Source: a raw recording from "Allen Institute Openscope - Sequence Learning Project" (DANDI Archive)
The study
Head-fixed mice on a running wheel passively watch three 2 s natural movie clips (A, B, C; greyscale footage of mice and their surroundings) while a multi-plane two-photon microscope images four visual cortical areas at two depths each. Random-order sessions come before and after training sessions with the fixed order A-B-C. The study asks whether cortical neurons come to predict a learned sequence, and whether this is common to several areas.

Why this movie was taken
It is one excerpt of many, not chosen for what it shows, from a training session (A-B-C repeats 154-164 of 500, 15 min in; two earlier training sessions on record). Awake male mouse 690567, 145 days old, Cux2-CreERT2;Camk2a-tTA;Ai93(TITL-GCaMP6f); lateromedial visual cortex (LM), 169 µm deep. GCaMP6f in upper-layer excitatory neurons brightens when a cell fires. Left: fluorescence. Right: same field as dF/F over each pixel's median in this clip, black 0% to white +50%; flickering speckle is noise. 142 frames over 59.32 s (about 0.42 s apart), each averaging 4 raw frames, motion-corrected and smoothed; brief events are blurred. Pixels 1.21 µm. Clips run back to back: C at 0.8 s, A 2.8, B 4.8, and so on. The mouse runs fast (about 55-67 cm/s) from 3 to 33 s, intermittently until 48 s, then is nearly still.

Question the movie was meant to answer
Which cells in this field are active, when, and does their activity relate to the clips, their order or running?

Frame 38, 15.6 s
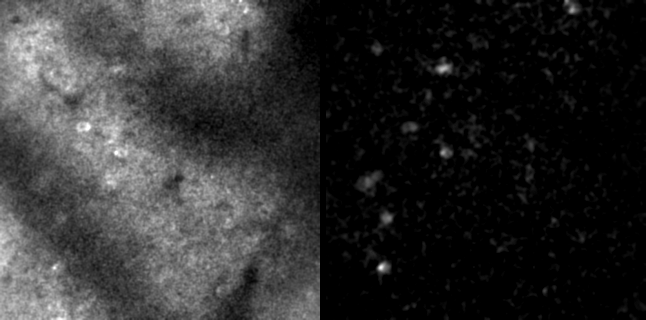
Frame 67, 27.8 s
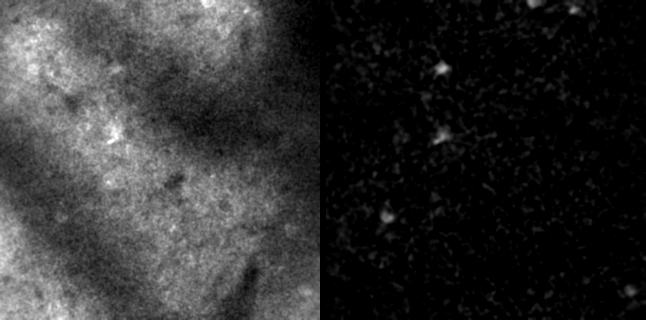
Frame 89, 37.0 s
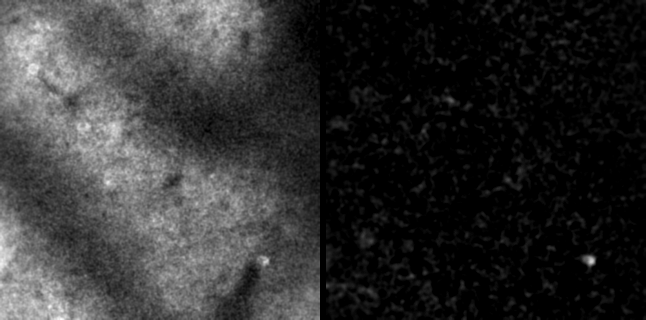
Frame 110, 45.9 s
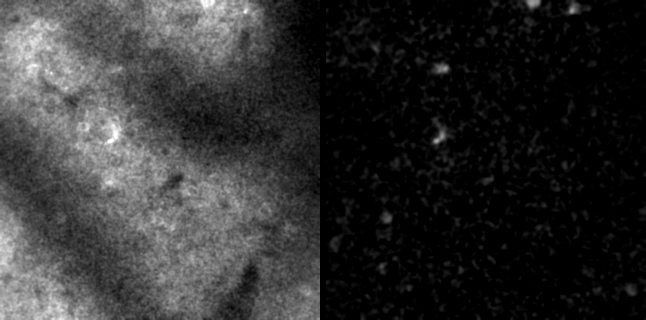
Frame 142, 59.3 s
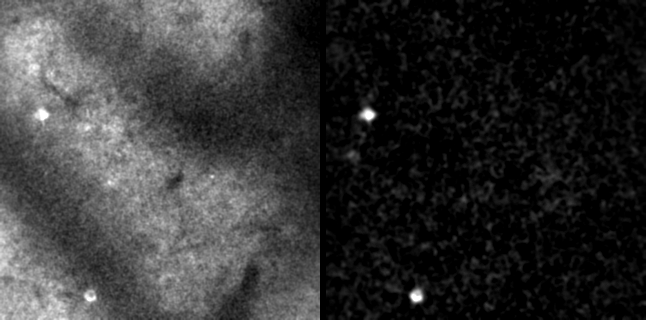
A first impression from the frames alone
A late-A neuron keeps its clip timing but fires strongly only when the mouse slows or stops. Seen and measured in the notes: events at 34.5, 40.4, 52.6 and 58.5 s, each about 1.6-1.8 s into A. It is weak at 4.6 s, silent in the following fast-running cycles, and silent at 46.5 s when running has resumed. The A and C groups change the opposite way. Known: locomotion can raise or lower visual responses. Inference: running may recruit inhibition onto this cell, or stillness may bring a different gaze that puts its preferred feature in its receptive field. The off-on-off pattern argues against simple drift with time. The sample is one cell and four strong events.

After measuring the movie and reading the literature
A movie-tuned neuron responds mainly when mouse stops
In one minute of recording from a mouse's visual cortex, one nerve cell flashed near the end of the same two-second film clip on all four showings when the mouse was slow or still and on one of six when it ran, while most other film-driven cells did the reverse.

What is missing comes first. The cell's dependence on running rests on ten showings in one minute. It could not be repeated: on day 140 the mouse did not run, and on day 141 the cell lay out of focus. No gaze, pupil or inhibition is recorded here.

The cell is real and its timing is as described. A soma beside a small branching vessel fires about 1.5-1.7 s into clip A: late-A peaks 20, 0, 6, 3, 4, 50, 32, 3, 26 and 48%. It exceeded 8% on 4 of 4 slow or still showings and 1 of 6 running ones. Taken alone this gives p = 0.005, but corrected for choosing the cell among 51 clip-locked ROIs it is p = 0.06-0.09, and the correlation with speed is not significant. The 4.6 s response, during fast running, is close to the smallest still response, so "strongly only when the mouse slows" is too strong. Only the 44.9 s showing separates state from slow change for this cell.

A focus change is unlikely: running and still averages of the surrounding tissue agree as well as split halves within running (0.972 against 0.974). The display's fixed baseline cannot switch with running, and the left panel gives the same order. A short excerpt could still exaggerate the contrast.

The opposite change in other cells is better supported. Chosen without regard to state, 42 of 51 clip-locked ROIs were stronger in running and 9 in stillness. On day 141, 9 of 13 active running-preferring ROIs were again larger in both running A cycles than in all six still ones; four were not.

Day 140 adds the most. Before training, with clips in random order, the same soma fired late in A on 5 of 9 showings and hardly in B, C or grey (p = 0.0004). The tuning is therefore visual and did not need sequence training. But the mouse was still throughout and the cell failed on 4 of 9 showings, so stillness is not sufficient. Pooled, still is 9 of 13 against running 1 of 6 (p = 0.057). Other cells did not reveal what differed on the failed showings (p = 0.11). The second, dimmer still-preferring soma did not covary with the first on day 140.

I infer a stable visual response that is probably reduced in the running state, by an unknown route; gaze and chance remain live rivals. The nearest paper opened, PMC8967903, already reports negatively running-modulated cells across mouse visual areas; PMC9481246 and PMC8397750 report movie responses varying with behaviour, and timing kept while gain varies. What is left is one single-cell example in LM. All 500 repeats, matched for gaze and pupil, would decide it.

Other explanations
1) Gaze or pupil differs when still, moving the feature in or out of the receptive field (a route within the best explanation). For: failures in stillness on day 140 (4 of 9) fit wandering gaze. Untested. About 0.3. 2) Chance from spontaneous failures plus selection of this cell. For: 4 of 9 still failures on day 140; pooled still 9 of 13 against running 1 of 6, two-sided p = 0.057; selection-corrected p = 0.06-0.09; 9 of 51 ROIs lean to stillness and some would by chance. Against: uncorrected p = 0.005. About 0.2. 3) Axial shift on running. Against: run and still averages of the local field correlate 0.972, split halves of running 0.974; in-plane shift 0.05 px or less; core/ring 1.14 against 1.15. About 0.04. 4) Slow change over the minute. Against: only one showing (44.9 s, 3%) separates this from state for this cell; rank correlation with cycle number 0.41, p = 0.24; but other cells switch back on in that same cycle. About 0.1. 5) Learned sequence signal. Against: tuning present before training, after different preceding clips. For the tuning below 0.03; an effect of training on the state dependence is untested. 6) Locomotion-driven SST or other inhibition: possible, untested.

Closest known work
Nearest: PMC8967903 (opened at passages). Allen two-photon data from six visual areas including LM, Cux2 layer 2/3 cells and natural movies; running tuning is diverse in every area; 3209 negatively and 2577 positively correlated cells; almost the same with pupil size; net negative mainly in anterior areas. Same: negatively modulated cells in mouse visual areas during visual stimuli. Differs: population correlations; the passages read do not follow one cell's time-locked movie event through changes of state. PMC9481246 (opened at passages): movie repeats differ with pupil and running; most units positively, a smaller group negatively modulated; behavioural and stimulus modulation largely independent; supplementary captions show eye position across movie repeats. Its main analysis as read is V1. PMC8397750 (opened at passages; abstract): V1 movie episodes stable in time but variable in gain over weeks; leaves open whether behaviour causes the heterogeneous gain. Abstract only: PMC5946730 and PMC5289925, PMC9020820. Left as new: one worked LM example of a movie event kept at the same phase 5 days apart, with an amplitude that differed between states in one minute. No new principle.

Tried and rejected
Selection-corrected permutation: p = 0.06 (standardised) and 0.09 (raw), not significant. Correlation with 3 s speed: not significant (-0.54, p = 0.11); finer speed is not available. Day 140: whether other cells distinguish the A showings on which this cell fired from those on which it failed: population similarity within against between groups p = 0.11, mean activity 2.4 against 2.0%, so no internal-state account of the failures was found. Second still-preferring cell: covaries with the first here (r 0.73), not on day 140 (0.09) or at its matched place on day 141 (0.02, with the first cell out of focus). Day 141 at this cell's place: diffuse late-A rise 6.0% still, 4.4% running, 2.5% slow, which gives no support for suppression by running. Running group on day 141: 4 of 13 active ROIs did not repeat. Low-threshold scan of a check: many edge and background peaks, not used. Alignment of same-mouse movies: cc 0.84-0.89 with day 140, 0.66-0.71 with day 141. Movies of other mice were not opened because they cannot hold this cell.
Processing: averaging four frames (0.42 s) blurs timing and could lower a brief event's peak; the 3 s speed bins hide exact starts and stops; the right panel clips at 50%, the left near 19% here. The dF/F median and damping are fixed per pixel, so they cannot switch with running, and the left panel shows the same ordering, with the 4.6 s event nearly level. A one-minute excerpt with 4 and 6 showings can exaggerate a contrast.

